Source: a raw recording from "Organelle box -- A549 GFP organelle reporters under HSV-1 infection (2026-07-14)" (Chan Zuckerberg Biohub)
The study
Live A549 human lung adenocarcinoma cells, each well carrying one GFP-tagged organelle marker, are left uninfected or infected with mCherry-tagged herpes simplex virus 1 (HSV-1) at MOI 3 and imaged every 3 h on a spinning-disk confocal.

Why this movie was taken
It is an uninfected control, one of 18 control fields (wells A4, B4) filmed with this marker alongside 32 infected fields (wells C4, D4). It was not chosen for what it shows and may be uneventful. Top left: GFP-tagged MAP1LC3B, a marker for autophagosomes, as a maximum projection that may not span the cells' whole depth. Top right: label-free phase, one plane. Bottom left: the virus's mCherry channel, one plane; no virus was added to this well. Bottom right: Hoechst (DNA), one plane. There are 7 frames, at 0, 3, 6, 9, 12, 15 and 18 h after virus was added to the infected wells; 0.351 µm per pixel. Cells can move, divide or detach unseen between frames. Fluorescence is shown at gamma 0.7 with fixed contrast, and the brightest parts can saturate. Bleaching, drift and focus are uncorrected. Fields of one well may overlap and are not independent replicates.

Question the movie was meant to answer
Without virus, how do the MAP1LC3B signal, the cells and their nuclei look over 18 h, as a baseline for the infected wells?

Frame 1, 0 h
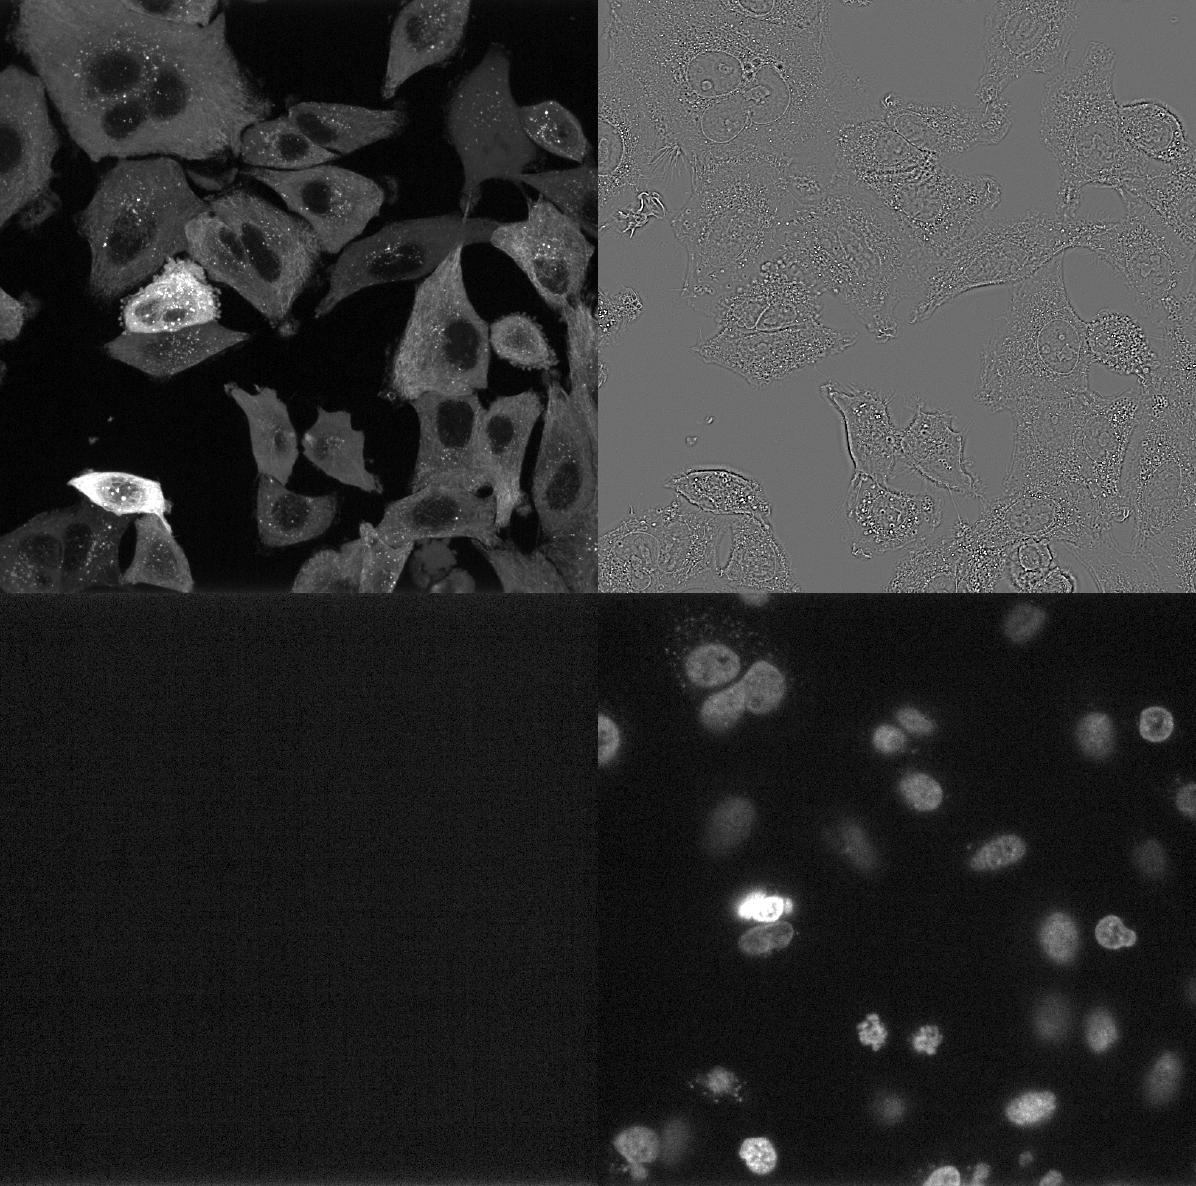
These A549 lung carcinoma cells carry out autophagy at a low, steady level. GFP-MAP1LC3B is normally spread through the cytosol; when a cell builds an autophagosome, LC3B is attached to lipid on the forming membrane and concentrates into a punctum. Fusion with lysosomes then degrades the contents, so punctum number reflects the balance of formation and clearance, not flux alone. HSV-1 is known to restrain autophagy in some cell types (PMC9655901), so this virus-free well shows how far puncta and nuclei vary unprovoked.

At the start, most cells hold diffuse LC3B with scattered puncta, often near the nucleus, consistent with basal autophagy. Expression differs widely: two cells are far brighter, and their large puncta may partly reflect overexpression or aggregation. One of these is contracted and blebbed, with two very bright, compact nuclei that still exclude LC3B, so contractile stress or a recent division that left two nuclei fits better than established death. The monolayer is subconfluent, leaving room for spreading and division. Two neighbouring cells have small, lobed nuclei and facing bright LC3B spots, probably daughters finishing division with a midbody between them. At the lower edge, two dim, rounded, blebbed neighbours hold even smaller nuclei (about 25–40 µm²), probably a second pair just leaving mitosis. A very large cell contains three nuclei, perhaps from failed cytokinesis or fusion. The viral mCherry channel shows only background, as expected.

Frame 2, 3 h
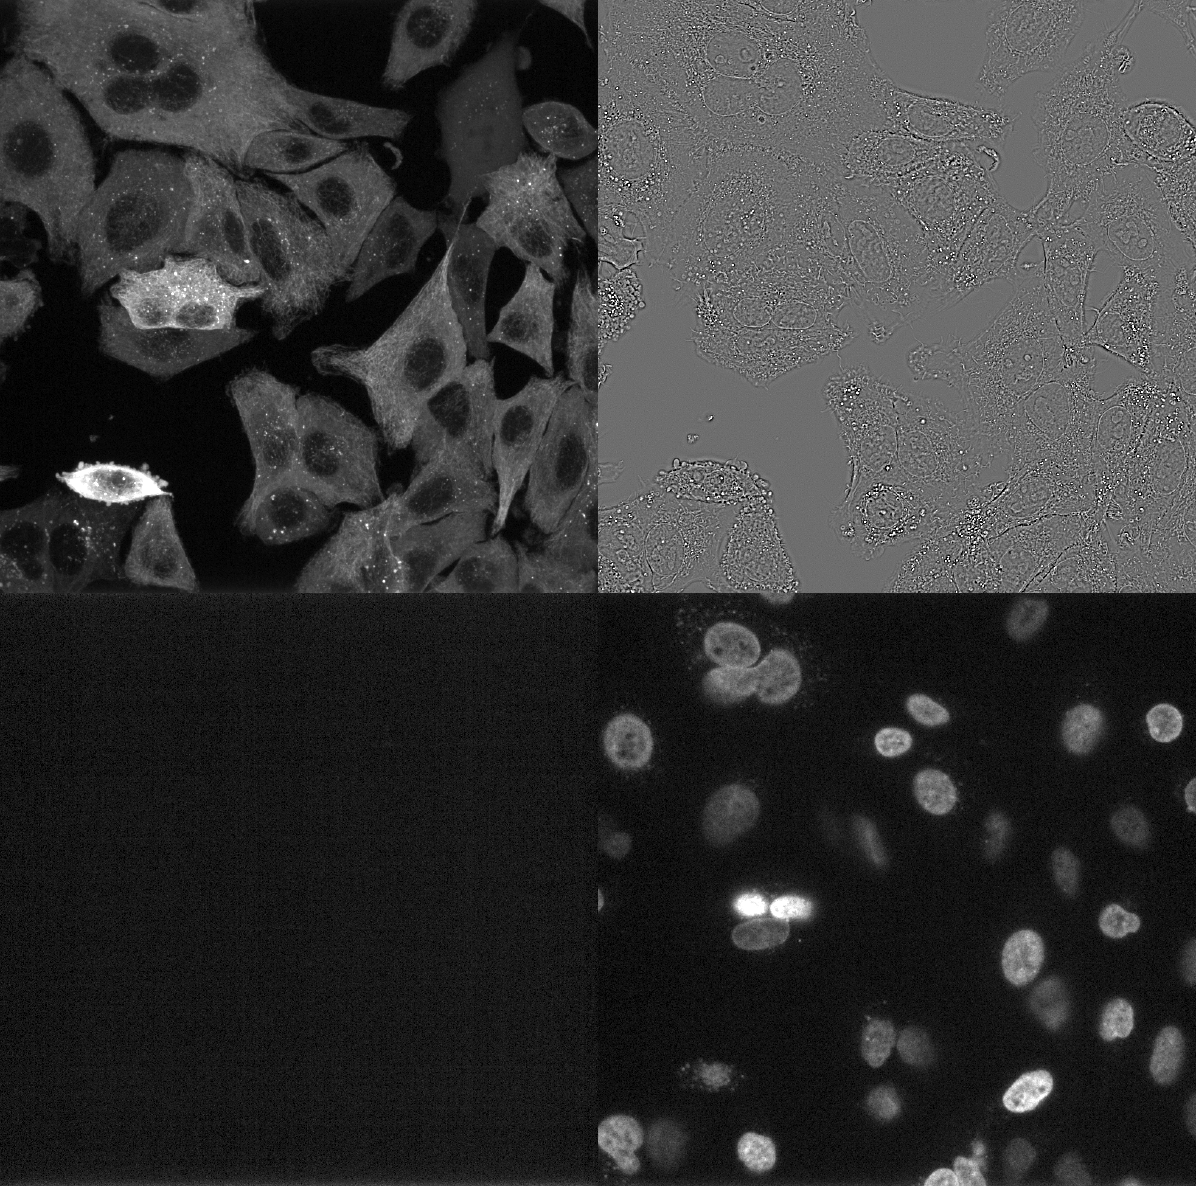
Without virus, the cells are completing divisions, spreading and moving into free space, while LC3B puncta remain scattered and variable between cells. The two presumed daughters have flattened against each other; their lobed chromatin is now in smooth oval nuclei that exclude most LC3B, confirming recent mitotic exit. Their once sparse puncta now gather near the nuclei, perhaps as autophagosome formation or vesicle clustering recovers in G1. The dim, blebbed pair at the lower edge appears to have done the same: two spread cells with much larger, smooth nuclei now fill that space. One elongated cell appears replaced by two similarly dim cells with smaller nuclei, so it probably divided unseen.

The blebbed bright cell has spread and lost most of its blebs, and its two intact nuclei have separated slightly while remaining very bright, so its contraction was not the start of death. A second blebbed cell also flattened, while the brightest spindle-shaped cell has gained blebs. Blebbing can therefore be reversible here, probably reflecting cortical contractility. The three-nucleus cell persists, and mCherry remains at background.

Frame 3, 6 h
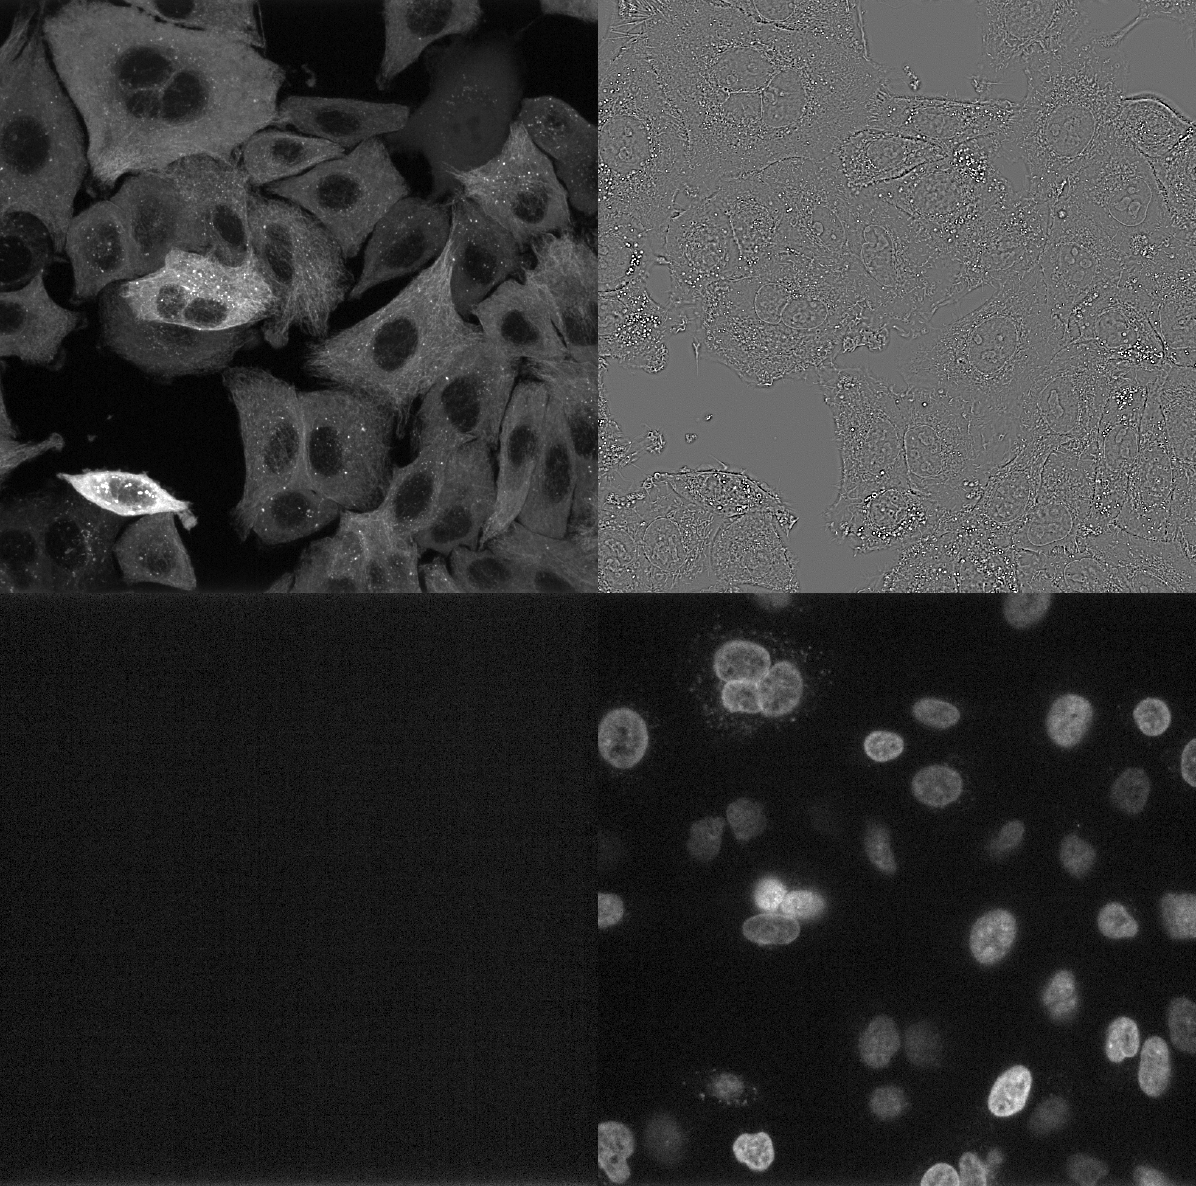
The uninfected cells keep dividing and spreading, with no field-wide shift in autophagosome signal. A large cell above the bright binucleate cell, which had one broad nucleus at 3 h, is now replaced by two neighbours with smaller nuclei and a border between them, so it almost certainly divided unseen. The bright binucleate cell has spread further and lost its jagged edge, and its nuclei stain less intensely. This supports recovery rather than death, perhaps after a division that left two nuclei, although focus could contribute to the dimming. The spindle-shaped cell has lost most of its blebs again.

LC3B puncta stand out more in both bright cells but look fewer or weaker in some dim cells near the lower edge, so turnover is not synchronized. Several spread cells also show fine LC3B filaments, including one that withdrew its blunt protrusion and broadened. LC3 is known to associate with microtubules, so these are probably not autophagosomes. mCherry stays at background.

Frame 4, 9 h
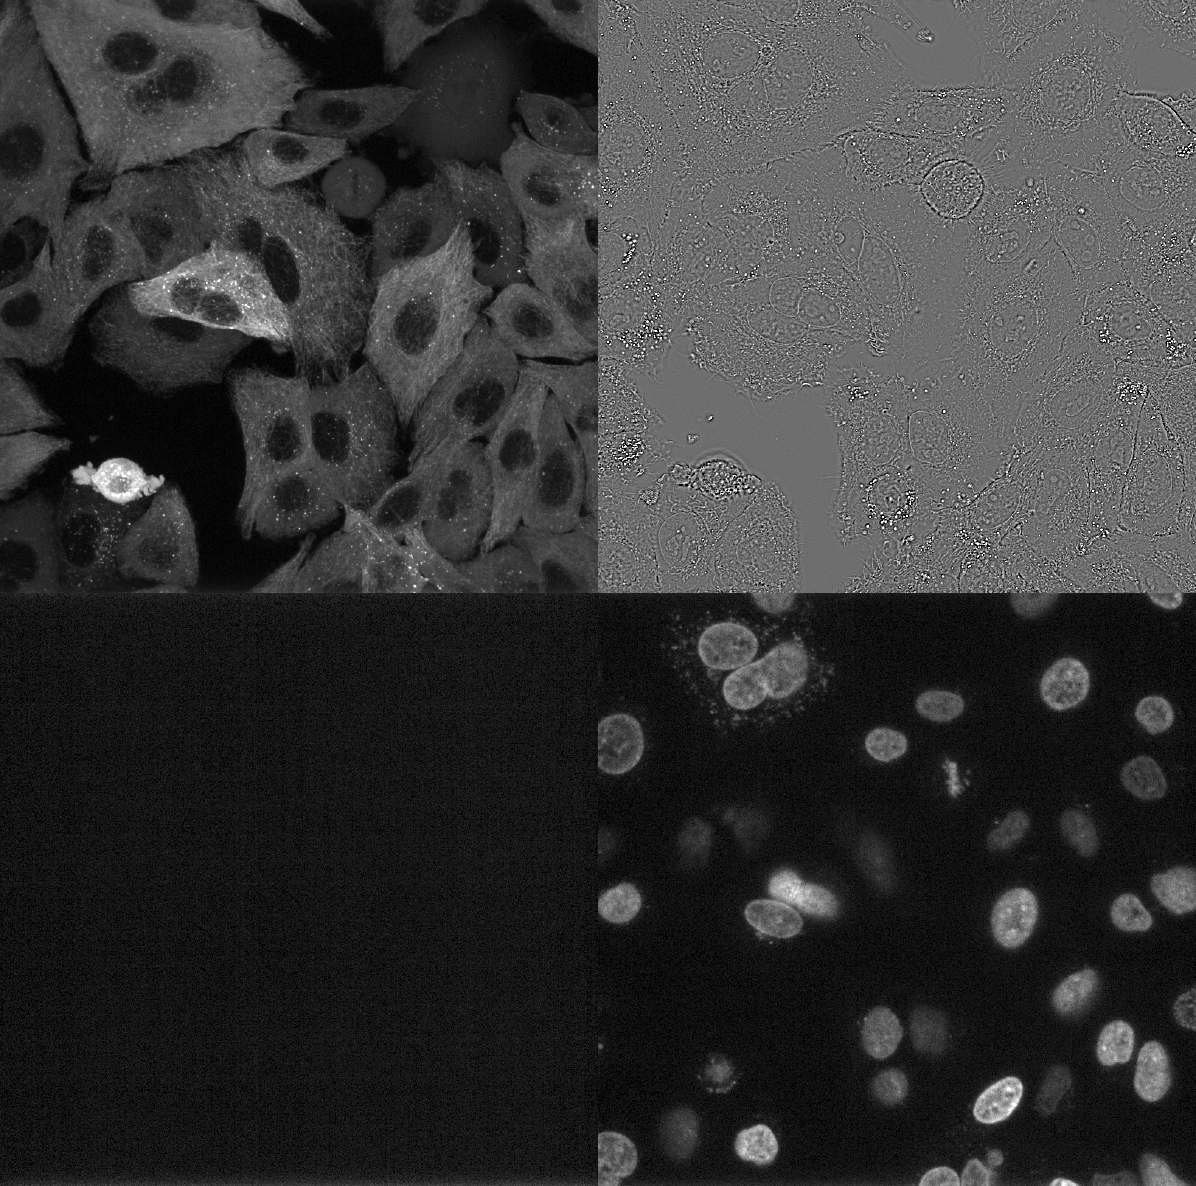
One cell has now been caught in metaphase, the first direct view of chromosome alignment here. The polygonal cell that had one oval nucleus at 6 h has rounded up, and its chromatin forms a narrow plate seen edge-on. LC3B now fills the cell around the plate, as expected once the nuclear envelope has broken down, with few puncta. Autophagosome formation is reported to fall in mitosis in some cells, but rounding and one time point cannot establish that here. Faint DNA specks beside the plate could be unaligned chromosomes or cytoplasmic Hoechst staining like that around the three-nucleus cell.

The brightest spindle-shaped cell has contracted into a ball with blebbed ends. It shows no clear mitotic chromosomes, so contractile stress or early detachment is more likely, though it has recovered from blebbing before. The bright binucleate cell stays spread and intact. Elsewhere, LC3B puncta remain uneven between cells and filaments persist, without a field-wide shift; mCherry stays at background.

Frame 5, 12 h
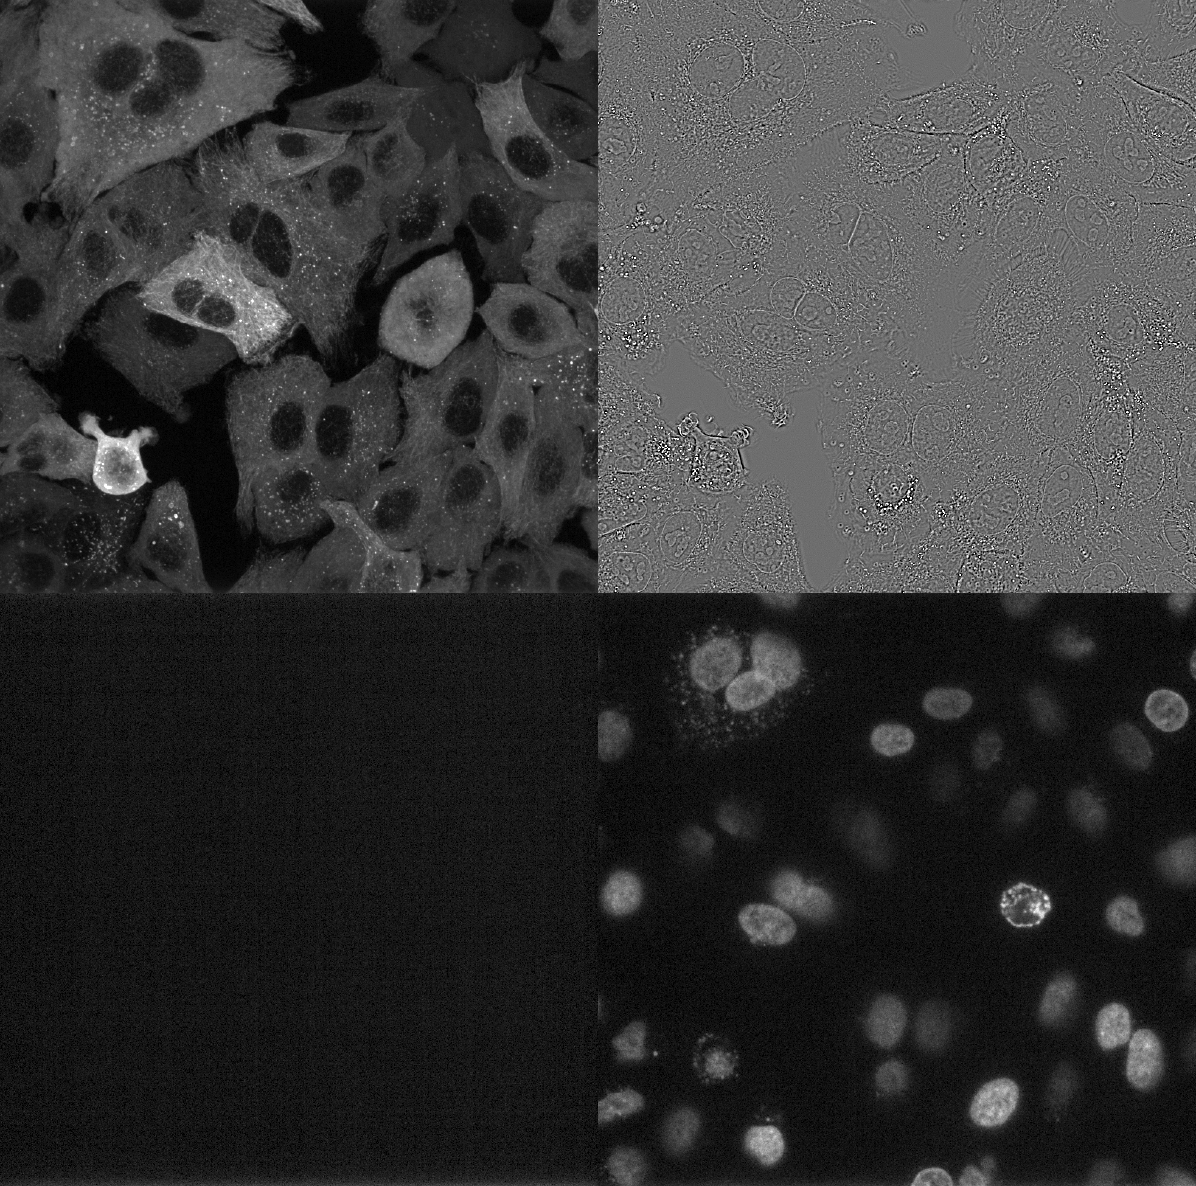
The uninfected cells continue to cycle: two divisions have finished and another has begun. Where the metaphase cell sat at 9 h, two small, flattening neighbours now lie side by side, each with its own nucleus excluding LC3B and a few puncta. Its chromosomes therefore almost certainly separated, and both daughters re-attached within 3 h. The large, dim cell near the upper edge, which had one broad nucleus of about 260 µm² at 9 h, is now replaced by two equally dim cells with nuclei about half that size, so it very probably passed through a whole mitosis unseen.

The spread, filament-rich cell nearby has pulled in its pointed ends, and its chromatin has condensed into a beaded ring. LC3B exclusion over the nucleus has become small and blurred, so this is probably late prophase or prometaphase, with the envelope opening. Its cytoplasmic LC3B filaments have vanished, as expected if they followed interphase microtubules, which LC3 is known to bind (PMC2843706) and which are reorganized for the spindle.

The brightest cell has reopened from a ball and extends two blebbed arms, arguing against irreversible detachment. Puncta look more prominent in many interphase cells, including the three-nucleus cell, perhaps through more autophagosome formation or slower clearance; focus may contribute. mCherry stays at background.

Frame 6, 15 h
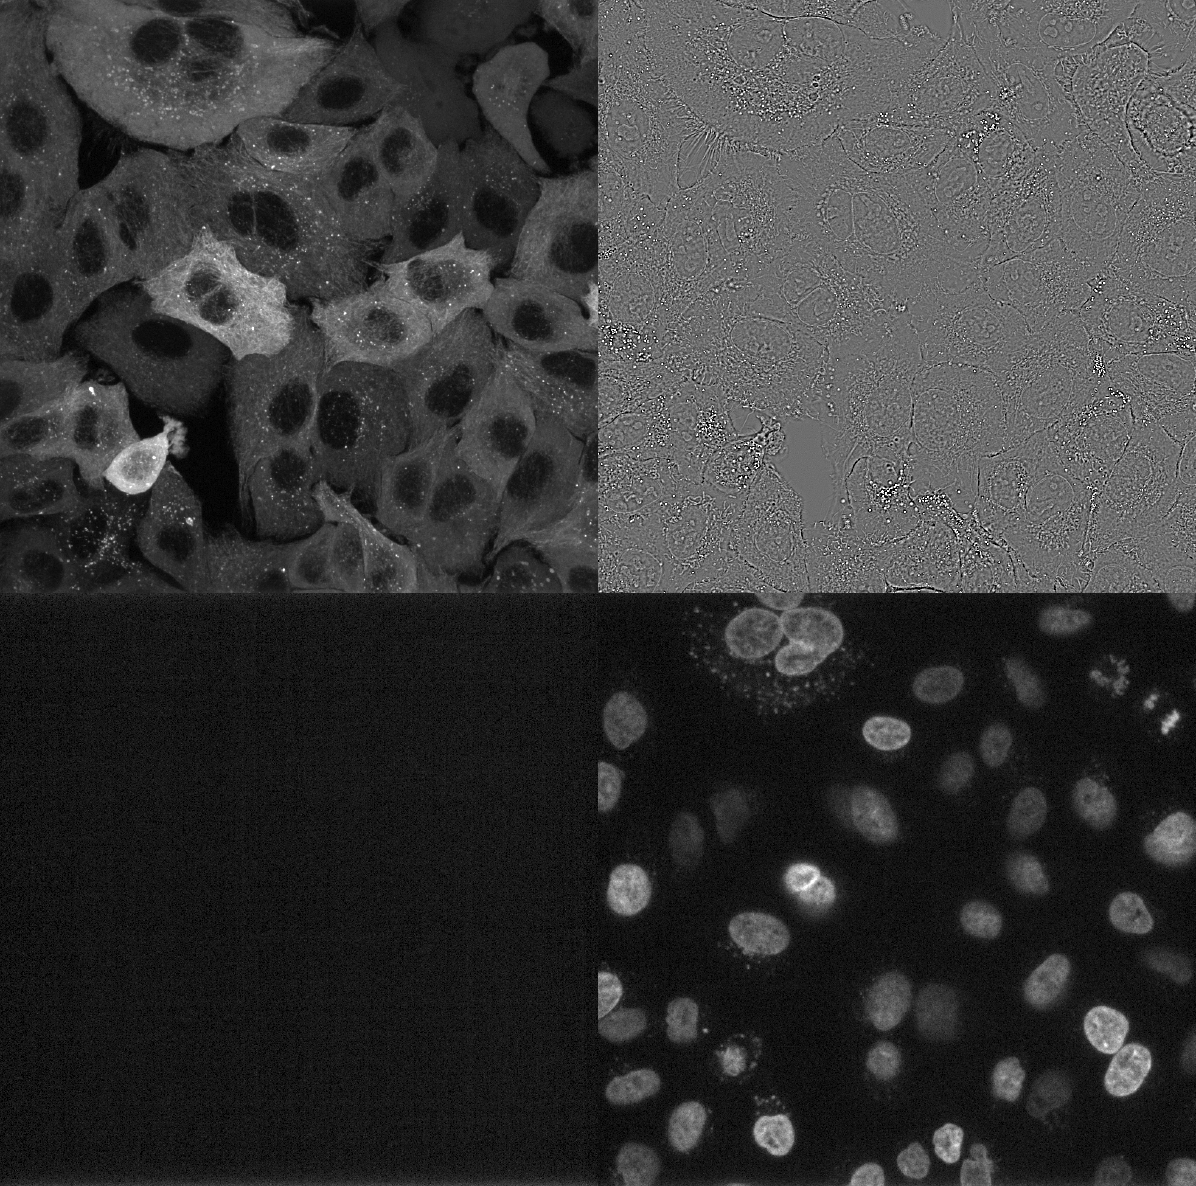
The control cells are still cycling: the cell in late prophase or prometaphase at 12 h has been replaced by two spread neighbours with smooth nuclei that exclude LC3B, so it almost certainly divided. Faint LC3B filaments are returning in both, consistent with the idea that these follow interphase microtubules, and puncta lie near their nuclei. Two adjacent cells near the upper edge have meanwhile entered mitosis. One has clumped chromosomes in a loose ring, probably prometaphase, and LC3B now fills its former nuclear area. The other is probably in anaphase: its chromatin forms two parallel bars about 10 µm apart, as expected of sister chromosome sets moving to opposite poles. One set looks shorter and dimmer, probably because a tilted spindle places it partly outside the single Hoechst plane.

The three-nucleus cell has rounded its margin, leaving apparent retraction fibres, and its puncta cluster beside the nuclei, where autophagosomes are known to be transported along microtubules for lysosomal fusion. The bright binucleate cell shows fewer distinct puncta, again arguing against a shared trend. Spreading has nearly closed the gaps. The brightest cell remains contracted, now with one blebbed tail; its nucleus is as small as at the start but no smaller, so lasting stress is possible without clear sign of death. mCherry stays at background.

